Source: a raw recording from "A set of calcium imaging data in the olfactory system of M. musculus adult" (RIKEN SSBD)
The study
In vivo two-photon GCaMP imaging at several stages of the adult mouse olfactory system, comparing activity during nasal airflow (natural breathing, artificial sniffing or continuous flow) and during odors at several dilutions.

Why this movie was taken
It is one trial of a concentration series with acetophenone, guaiacol and blank trials; nobody chose it for what it shows. The mouse is tracheotomized, with artificial sniffing at one cycle per 0.6 s (inferred). GCaMP3 (brighter when calcium rises) is in mitral/tufted cells of the olfactory bulb, probably dendrites in glomeruli (inferred). Odor: guaiacol 1:2700, read from the file label. Stimulus times were not recorded; onset near 55 s is an estimate from other sampled trials of the series, and the end is unknown. Both panels show the same 497 x 24 µm strip, 0.66 µm per pixel, enlarged 3x. Top: fluorescence, fixed contrast, lightly smoothed. Bottom: dF/F against the mean of 48-53 s, 4 µm blur: black no change, red +30%, yellow +80%, white +150% or more, blue -25%, cyan -50%. 208 frames, 0.106 s apart, each the mean of 3 scans, cover 48.0-69.8 s of a 73 s recording. Detector offset was not subtracted, so dF/F sizes are approximate; motion and bleaching are uncorrected.

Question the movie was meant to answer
Does fluorescence in the strip change over the trial at this guaiacol dilution, and if so where, when and in which direction, and does it follow the sniff cycle?

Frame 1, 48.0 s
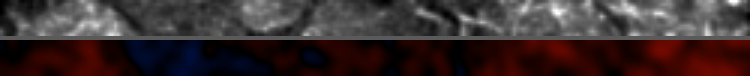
The strip most likely crosses several glomeruli of the olfactory bulb, where sensory axons carrying the same odorant receptor converge on the apical dendrites of mitral and tufted cells. Those dendrites carry GCaMP3, so calcium entering through synaptic channels and during spikes makes them brighter. The rounded, fairly bright patches of neuropil look like separate glomeruli, the thin bright processes between them are probably dendrites, and the dark gaps could be vessels or unlabelled periglomerular cells. Because the mouse breathes through a tracheal tube, the nose receives air only in imposed sniffs, about one per 0.6 s. In other work airflow alone can excite sensory neurons mechanically, and local interneurons can inhibit mitral and tufted cells, so guaiacol may raise calcium in some glomeruli and lower it in others.

The bulb is now in its pre-odor state, about 7 s before the estimated onset. Calcium signal sits slightly above the baseline mean in the bright neuropil near both ends of the strip, and slightly below it in the dimmer neuropil beside one of these patches. These modest, uneven offsets could reflect ongoing airflow-driven activity caught at one sniff phase, but noise or small tissue movement would look similar, and one frame cannot show rhythm.

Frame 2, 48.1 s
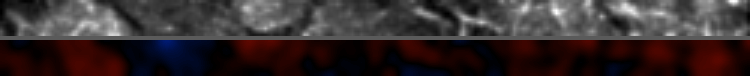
The bulb is still in its pre-odor state, and no calcium event stands out in this 0.1 s, about a sixth of a sniff cycle. The neuropil of the rounded glomerulus-like patch moves from near baseline to slightly above it, while the raised signal at the far end of the strip weakens. The bright neuropil near the opposite end stays slightly raised, and the dim neuropil beside it stays slightly low.

The changes are small and opposite in sign, but each runs through a whole patch at about 3-4%, more than the roughly 1.5% scatter of a patch average. The tissue holds its place, so neither photon noise nor sideways movement explains them easily. GCaMP3 cannot fall far in 0.1 s, but it can lose a few percent. One possibility is that the dendrites at the far end have passed their airflow-driven peak while those of the rounded patch are still rising. Two frames cannot separate that from slow drift or a change of focus, or show whether it follows the sniff.

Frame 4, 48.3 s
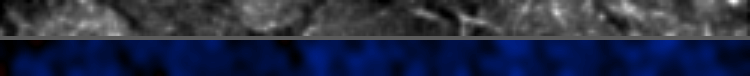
Calcium-dependent fluorescence falls together across nearly the whole strip within about 0.2 s, still well before the estimated odor onset. The drop starts in the neuropil and thin dendrites past the rounded glomerulus-like patch, while that patch's edge and the far end stay slightly raised. One frame later almost everything sits modestly below baseline, including the bright neuropil that had been raised, which weakens my earlier idea of a slower difference between glomeruli.

Glomeruli served by different receptors would share a fall if their mitral and tufted dendrites were clearing calcium after a common airflow drive, perhaps helped by local inhibition. The fall takes about a third of a sniff cycle, so it could be the declining phase of a sniff-locked signal. However, such uniformity also fits a small focus shift from heartbeat or breathing, or a change in excitation light. The dendrites hold their positions, arguing against a large sideways movement. Only repetition every 0.6 s would favour sniff coupling.

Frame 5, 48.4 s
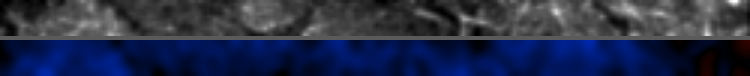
Most mitral and tufted dendrites in the strip stay modestly below baseline calcium, so the shared fall has lasted beyond a single frame. The exception is the neuropil at the end bearing the small bright spots, farthest from the broad bright glomerulus-like patch: it climbs by about 5% to near baseline, with small parts slightly above. The broad patch moves the other way, falling further to about -10%.

This uneven recovery argues against a simple dimming of the excitation light, which should lift everywhere together. One possibility is that a glomerulus at that end receives airflow-driven input earlier in the next sniff, since glomeruli differ in sniff phase in other work. The change is several times the scatter of a patch average, and the tissue does not move sideways, but a tilt of the focal plane could still brighten one end before the other. I would not call it an airflow response unless it spreads or repeats about 0.6 s later. Guaiacol is not expected yet.

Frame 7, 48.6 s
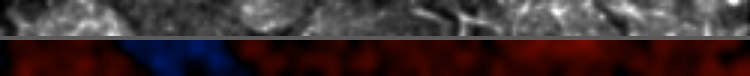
Calcium-dependent fluorescence recovers in most mitral and tufted dendrites over about 0.2 s, probably as the next imposed sniff drives airflow-sensitive input. The rise that began at the end with the small bright spots does spread: the neighbouring neuropil follows unevenly, then the rounded and broad bright patches pass modestly above baseline. The exception is the dim neuropil between those two patches, which stays below baseline.

That region's edges follow the dark gap beside the broad patch and reach toward the rounded one, so it may be a separate glomerulus with a later sniff phase or net inhibition. It was also low at 48.0 s, about one sniff ago, when both ends were raised, so I dismissed a difference between glomeruli too quickly.

High, low and high again within about 0.6 s fits sniff coupling, but one cycle cannot establish it, and tissue movement paced by the airflow could produce the same timing. Guaiacol is still not expected.

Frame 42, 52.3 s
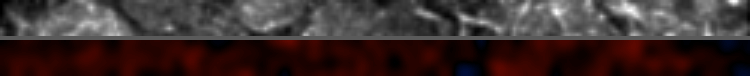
The mitral and tufted dendrites are still cycling around their pre-odor baseline, rising and falling by about 7% every 0.6 s, which strengthens sniff coupling. Both phases begin at the far end, about 0.07 s before the broad patch; the neuropil from beside the rounded patch to beyond the thin dendrites leads it by about 0.04 s, and the rounded patch moves with it. Such lags could mean that glomeruli receive airflow-driven input at different sniff phases.

The dim neuropil between those patches behaves differently. Its sniff modulation is only about 2%, and peaks roughly 0.06 s after the broad patch. On top of that its calcium signal drifts up, from a few percent below baseline at 48-50 s to about 5% above it from 51 s onward. It therefore stays slightly raised while its neighbours reach their trough. So its low state at 48.6 s was mainly a slow low level with a weak, late sniff rhythm added; slowly changing spontaneous drive or local inhibition could cause that.

A focus tilt paced by the sniff pump could also sweep along the strip, and the fall is fast for GCaMP3. However, the tissue shows no sideways movement with the sniff, and the dim region's sharp borders and near-absent modulation argue against movement or changing light alone.

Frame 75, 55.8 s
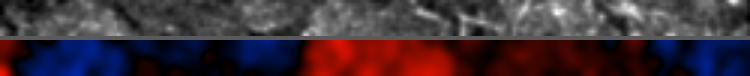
The bulb has left its shared pre-odor rhythm, and its glomeruli now diverge in sign, as expected if guaiacol has arrived, although its onset time is only estimated. All still peak together near 54.6 s; the split begins at about 55.1 s. The neuropil between the rounded patch and the thin dendrites then gains calcium signal: it rises to about 10% in one sniff, falls to baseline near 55.6 s, then climbs to roughly +20% within 0.2 s. This larger second rise suggests sniff-paced receptor input that is building, though two peaks are few. A small process cut by the strip's edge beyond the broad patch brightens with it.

The far-end neuropil misses its next peak and stays at about -5 to -13%, and the broad and rounded patches stay below baseline through nearly the whole cycle. Their mitral and tufted dendrites are probably losing airflow-driven activity, through local interneurons or reduced sensory input. In a blank trial of this series the broad and rounded patches fall by a similar amount at the same moment, so their loss need not be caused by guaiacol; a change in the air stream could do it. The far end rises in that blank, so its fall here is more likely due to the odor. The dim neuropil stays near baseline.

Sharp borders between opposite responses make movement or dimming a poor explanation for the split, and support separate glomeruli.

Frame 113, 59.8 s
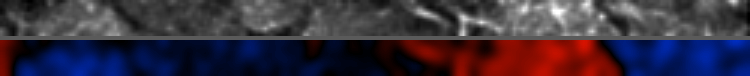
The main odor response has passed from one glomerulus to another. The neuropil between the rounded patch and the thin dendrites reached its largest peak, a little over +20%, at 56.4 s and has since faded sniff by sniff to peaks of about +12%, still about twice their pre-odor size. Receptor adaptation or local inhibition may have cut its drive.

The bright neuropil beyond the thin dendrites has instead grown more active with each sniff, its peaks climbing from about +13% at 56.3 s to +40% at 59.4 s. Its troughs have risen too, from below baseline to about +10%, so sniff-paced input now rides on a modest sustained elevation. The last such peak takes about 0.2 s to rise and 0.3 s to fall. Glutamate input to mitral and tufted dendrites can facilitate like this over repeated inhalations, especially in weakly driven glomeruli (PMC8059884), so slow recruitment of receptors or of local excitatory tufted cells could both contribute.

Across a sharp border, the far-end neuropil stays below baseline for nearly the whole time, consistent with continuing suppression, while the broad and rounded patches have climbed back over several sniffs to rhythmic peaks slightly above it. The border argues for separate glomeruli. The thin dendrites also stay raised, and they hold their position, so sideways movement does not explain it; a small focus shift is still possible.

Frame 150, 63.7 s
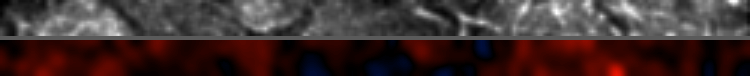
The glomerular responses end abruptly between about 61.2 and 61.8 s, and the bulb largely returns to shared, sniff-paced activity. The neuropil beyond the thin dendrites drops from peaks of 30-38% to peaks of about 12%, with troughs again slightly below baseline. The far-end neuropil is released from suppression in the same sniff and overshoots: its peaks reach about +14% at 62.3 and 63.0 s, more than before odor. The earlier responder, between the rounded patch and the thin dendrites, does the opposite and sinks about 4% below baseline on average. Excitation and suppression ending within one sniff suggests that the odor stream stopped rather than that receptors adapted, although its end time is unknown. The overshoot could be rebound from inhibition or recovery of sensory input.

The dim neuropil beside the broad patch changes too. From about 61.2 s its calcium signal sits near +5%, with a +12% peak at 63.2 s, and stays raised through its neighbours' troughs, again supporting separate glomerular drive.

One spot beside the dark gap, already rising slightly during the response, stays strongly raised from about 62.3 s, at 13-27% with a partial sniff rhythm. The surrounding tissue does not shift, and the same spot stays raised after odor in other odor trials of the series but not in the blank. It is therefore probably a single cell or process with slowly clearing calcium.

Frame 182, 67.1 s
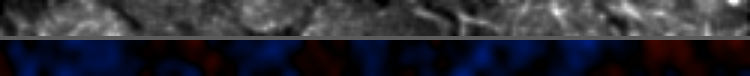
Most of the bulb is back in a state much like its pre-odor rhythm, but the dim glomerulus between the broad and rounded patches is not. Its mitral and tufted dendrites stay about 6% above baseline on average and give a burst near 66.1 s, reaching about +17% while their neighbours are already falling, then settle near baseline by 67.0 s. In other odor trials of this series the same glomerulus also becomes active after the odor, and in the blank it does not. That makes a delayed odor effect plausible, such as rebound from inhibition or late receptor input, though it is not proven.

The neuropil beyond the thin dendrites no longer reaches its peaks of about 12%: by 66.6 s it rises only about 4% above baseline and then falls modestly below it, as its neighbours do. Its remaining receptor drive has probably ended, and the far end has lost its overshoot.

The order within the sniff matches 52.3 s. The far end leads, the broad patch follows within about 0.1 s, and the dim neuropil peaks last, so this phase difference outlasted the odor.

Much of the strip sits 1-2% below its pre-odor mean, and the branching dendrites about 4%, which could reflect slightly reduced airflow drive, but also bleaching or focus drift. The spot beside the dark gap faded gradually between 64.0 and 65.1 s, which fits slow clearing of calcium.

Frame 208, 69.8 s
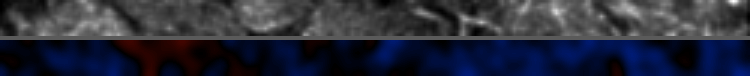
The mitral and tufted dendrites of the dim glomerulus between the broad and rounded patches are still active beyond the shared rhythm. They reach about +10% at 67.4 s, quieten, and then reach about +12%, locally 17%, near 69.1-69.2 s, staying raised as their neighbours fall. After a smaller plateau near 69.5 s the signal fades, and by 69.8 s it is only slightly above baseline. This is a weaker repeat of the burst at 66.1 s, again placed late in the sniff, so this glomerulus has been intermittently active for several seconds after the presumed odor. Rebound from inhibition, late receptor input or spontaneous activity could each do this. Its sharp borders argue against movement alone.

Elsewhere the pre-odor order persists: the far end recovers first, the broad patch follows within about 0.1 s, and most of the strip is low again by 69.8 s. The branching dendrites fail to rise above baseline even at the shared peak, so bleaching or focus drift remains possible there.

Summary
The strip probably crosses several glomeruli, where sensory axons drive the mitral and tufted dendrites that carry GCaMP3. Before odor, calcium signal cycles by about 7% every 0.6 s in most of them, with lags up to about 0.07 s relative to the broad patch, as expected if imposed airflow drives receptor input. The dim glomerulus is only weakly modulated and drifts slowly.

From about 55.1 s the glomeruli diverge. Neuropil between the rounded patch and the thin dendrites responds first, peaks a little over +20% at 56.4 s and fades to about +12%. Neuropil beyond the thin dendrites builds over eight enlarged sniff-paced peaks from 57.0 to 61.2 s, strongest at 59.4 s (about +40%). Its troughs rise to about +10%, so a modest sustained elevation accompanies the stronger sniff locking. The far end is suppressed by about 9% throughout; the broad and rounded patches are suppressed at first and recover by about 59 s. A small process at the strip's edge is raised throughout.

Everything reverses within one sniff at about 61.2-61.8 s. The far end overshoots, the first responder dips, a spot beside the dark gap stays raised for about 2.5 s, and the dim glomerulus becomes intermittently active, most strongly at 66.1 s (about +17%).

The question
Yes, fluorescence changes, in both directions and by glomerulus. The clearest increases are beyond the thin dendrites (57.0-61.2 s) and, earlier, beside the rounded patch. The clearest decrease is at the far end (about 55-61.5 s).

The response follows the sniff period, about 0.6 s before, during and after, although no airflow record confirms phase. The tissue shows no sideways movement that could explain it; focus shifts are not excluded, but hardly explain opposite responses across sharp borders.

The blank trial of this series sharpens the attribution. It has neither increase, and its far end rises instead of falling, so these changes are probably due to guaiacol. Its broad and rounded patches fall at the same time as here, so that early suppression need not be. With one trial and no stimulus times, this remains likely rather than proven.

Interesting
1. Glomeruli respond in sequence: one starts near 55.1 s and fades while another builds over the following sniffs. At guaiacol 1:100 in the same strip, the second responds within the first sniff instead, which suggests that weak receptor drive needs repeated sniffs to build up; facilitating input is known for weakly driven glomeruli (PMC8059884). I am fairly sure of the order and less sure of the cause. Repeated trials with recorded valve times, plus imaging of the sensory axons, would test it.

2. The dim glomerulus peaks late in the sniff before and after odor, and becomes active after it, with bursts at 63.2, 66.1 and 69.1 s. Other odor trials show late activity there and the blank does not, so an odor after-effect is plausible; rebound or late receptor input could cause it. I am fairly sure of the activity and unsure of its cause. Longer recordings, repeated blanks and blocking inhibition would help.

3. Suppression may have two sources. That of the broad and rounded patches also occurs in the blank, perhaps from a change in the air stream, but lasts longer there; that of the far end appears only with odor. Suppressed calcium in these cells is usually matched by reduced glutamate input in other work (PMC8059884), so less sensory drive is as likely as lateral inhibition. Confidence is moderate from single trials. Measuring airflow and imaging sensory axon terminals would separate them.

